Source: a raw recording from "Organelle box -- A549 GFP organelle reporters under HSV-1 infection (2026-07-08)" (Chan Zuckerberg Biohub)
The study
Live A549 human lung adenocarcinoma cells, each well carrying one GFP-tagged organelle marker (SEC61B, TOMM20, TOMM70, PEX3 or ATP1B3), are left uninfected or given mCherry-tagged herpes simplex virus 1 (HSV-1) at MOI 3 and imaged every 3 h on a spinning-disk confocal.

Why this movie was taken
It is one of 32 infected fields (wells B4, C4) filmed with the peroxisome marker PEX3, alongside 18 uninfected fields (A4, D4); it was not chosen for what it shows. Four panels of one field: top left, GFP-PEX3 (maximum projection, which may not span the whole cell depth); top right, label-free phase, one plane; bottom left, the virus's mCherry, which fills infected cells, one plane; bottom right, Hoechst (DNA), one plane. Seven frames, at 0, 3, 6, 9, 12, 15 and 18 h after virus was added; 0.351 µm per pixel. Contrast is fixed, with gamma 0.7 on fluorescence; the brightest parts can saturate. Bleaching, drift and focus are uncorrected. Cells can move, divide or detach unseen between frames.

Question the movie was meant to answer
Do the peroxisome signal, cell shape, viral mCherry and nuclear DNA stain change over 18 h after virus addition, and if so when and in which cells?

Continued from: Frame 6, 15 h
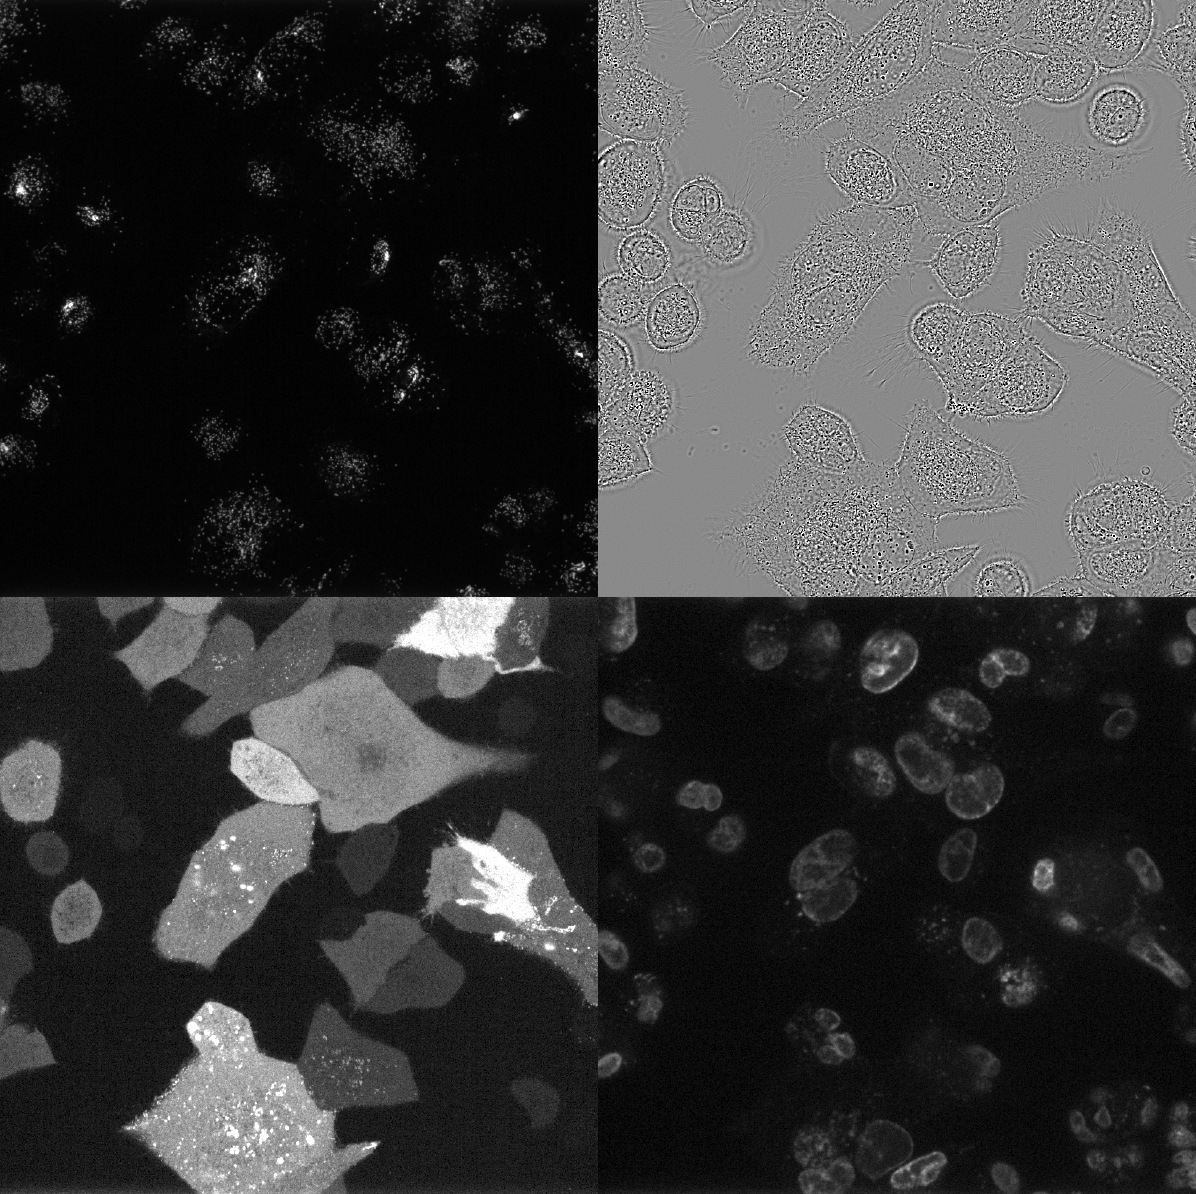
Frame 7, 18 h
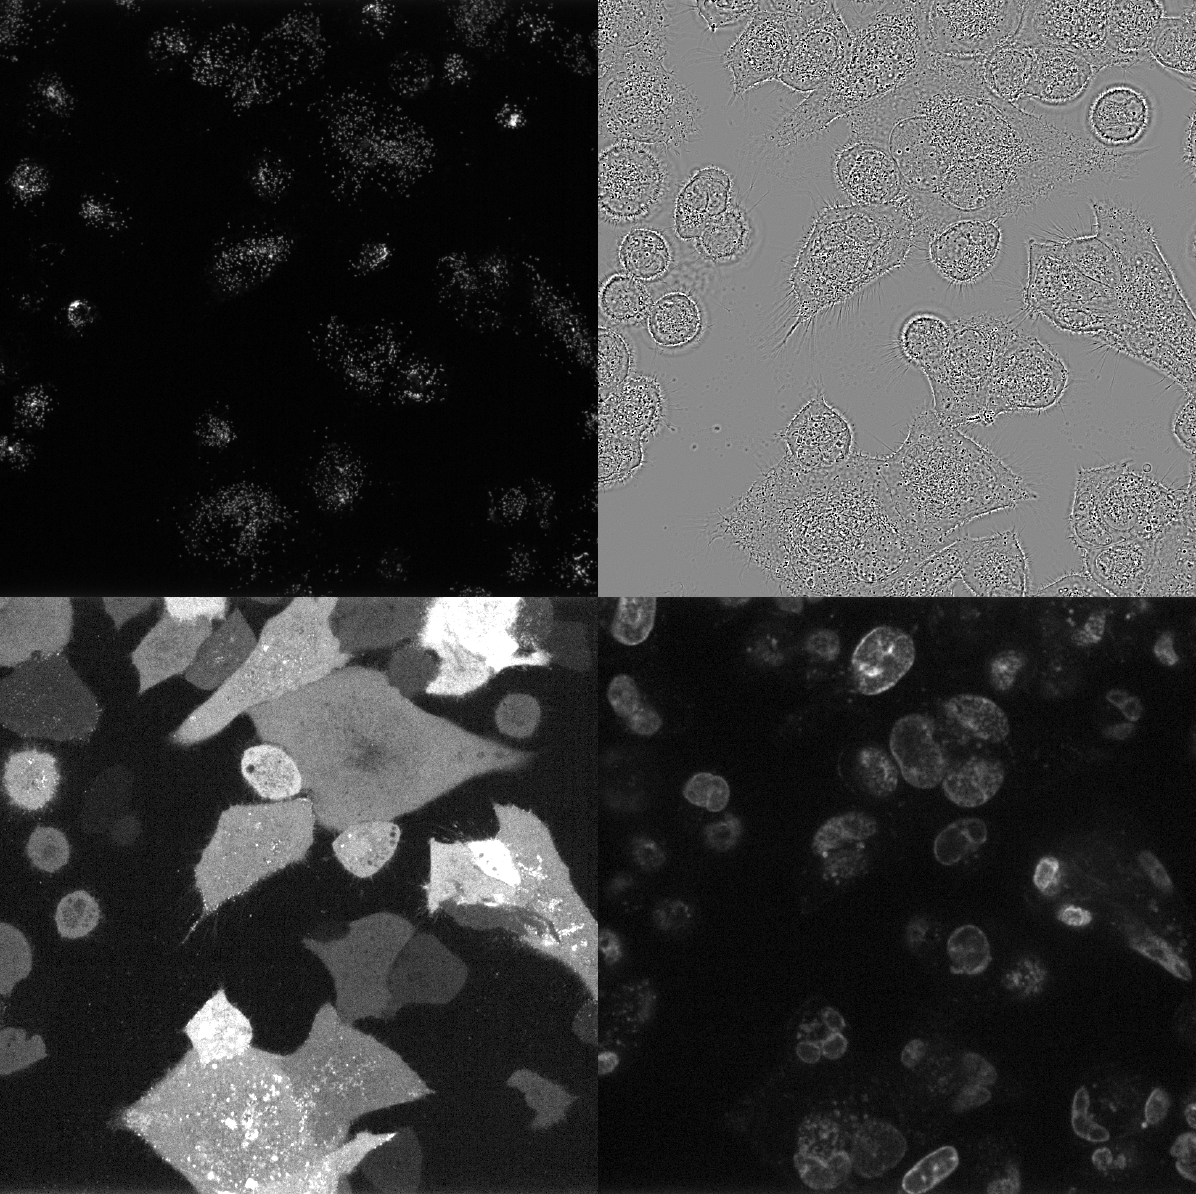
Infection is still spreading and intensifying, but cells are at different stages. The rounded cell at the far tip of the kite-shaped area is now clearly mCherry-positive, and the cell below that area has rounded, brightened sharply and filled with mCherry-free vacuoles, probably swollen endomembranes. The kite-shaped area remains near plateau.

The broad cell's upper neighbour is now much brighter and crisply bordered, so the equal signal at 15 h was probably coincidence, not fusion. The lower neighbour has overtaken the broad cell too. Its right neighbour has more than doubled and their border has softened in both mCherry and phase, but a step in level remains: fusion is possible, unproven. The branched cell's fingers have gone, leaving a compact bright oval with no nucleus visible in the Hoechst plane. The adjacent daughter-like cell has about doubled in mCherry, through its own expression or mixing.

The elongated binucleate cell has retracted, leaving a trailing fibre, and lost most of its large mCherry bodies from this plane. Chromatin rims persist in several nuclei. Many tight PEX3 clusters have loosened, perhaps as microtubule organisation fails (HSV-1 ICP0 dismantles microtubules in other cells, PMC2882321), with no clear increase in number; a few rounded cells keep theirs.

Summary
HSV-1 delivers its genome to the nucleus, redirects host transcription and progressively remodels the cell. At 0–3 h these A549 cells were still spreading and probably dividing, with no mCherry above background. Very faint mCherry appeared at 6 h in about four cells, while others were already retracting. By 9 h about ten cells or groups clearly expressed it and a few more were just detectable; more than twenty-five cells by 12 h and more than thirty by 15 h, with further brightening at 18 h. Neighbours differed greatly in timing and level, probably reflecting uneven viral dose and entry, later spread or cell state.

The sheet broke into rounded and spread cells separated by gaps, probably as adhesion and cytoskeletal organisation failed. From 6 h in two faintly positive cells, and widely from 9 h, nuclei carried smooth Hoechst-poor regions with chromatin at the rim, as expected of viral replication compartments (PMC6832731). Peroxisomes, marked by PEX3, remained discrete. They gathered tightly in some contracting cells, while many clusters loosened by 15–18 h.

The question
Yes for all four, though not cell by cell. mCherry gives the clearest change: absent at 0–3 h, barely visible at 6 h, over about a fifth of the field at 9 h and three fifths by 15–18 h. Shape changes from 6 h, often before mCherry is detectable. Chromatin rims follow mCherry closely and are common by 15–18 h. In two uninfected fields the cells stayed spread, kept dividing and showed no such rims, so these changes go with infection. Hoechst dims in uninfected fields too, but by 6 h it had fallen further here, so bleaching is only part of it.

PEX3 loosens, and its detectable puncta fall by about a third and its total signal by about 60% by 18 h. The three other infected fields checked also lose puncta and signal; the two uninfected ones gain puncta and hold or gain signal, so bleaching alone does not explain it. Two flat infected cells kept their total PEX3 signal roughly steady from 9 to 18 h, so the field's loss may come largely from rounded cells leaving the imaged depth or detaching, or from reduced synthesis. There is no clear rise in number, although HSV-1 increases peroxisome biogenesis in other work (PMC9366835).

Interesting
1. Cells rounded before mCherry became visible, and some later turned positive. Early viral proteins below detection could loosen adhesion; stress from imaging alone is unlikely, because uninfected fields filmed alongside stayed spread. I am fairly sure of the order and of the link to virus addition, unsure of the mechanism. Compare UV-inactivated-virus wells, using an immediate-early reporter.

2. The kite-shaped cell probably formed by fusion. At 6 h phase and PEX3 show separate cells there; by 9 h three nuclei lie in one evenly mCherry-filled outline, and by 12 h its two PEX3 clusters have merged. I am fairly sure it is multinucleate, moderately sure it fused. Mix cells with two different cytoplasmic or membrane dyes, image every few minutes and block viral gB.

3. mCherry specks in the elongated binucleate cell became larger bodies by 12–15 h, then mostly left the plane by 18 h; the broad cell kept many. They may be lysosomes, autophagosomes or aggregates. I am sure of the bodies, not their identity. Use LysoTracker, LC3 and bafilomycin with z-stacks.

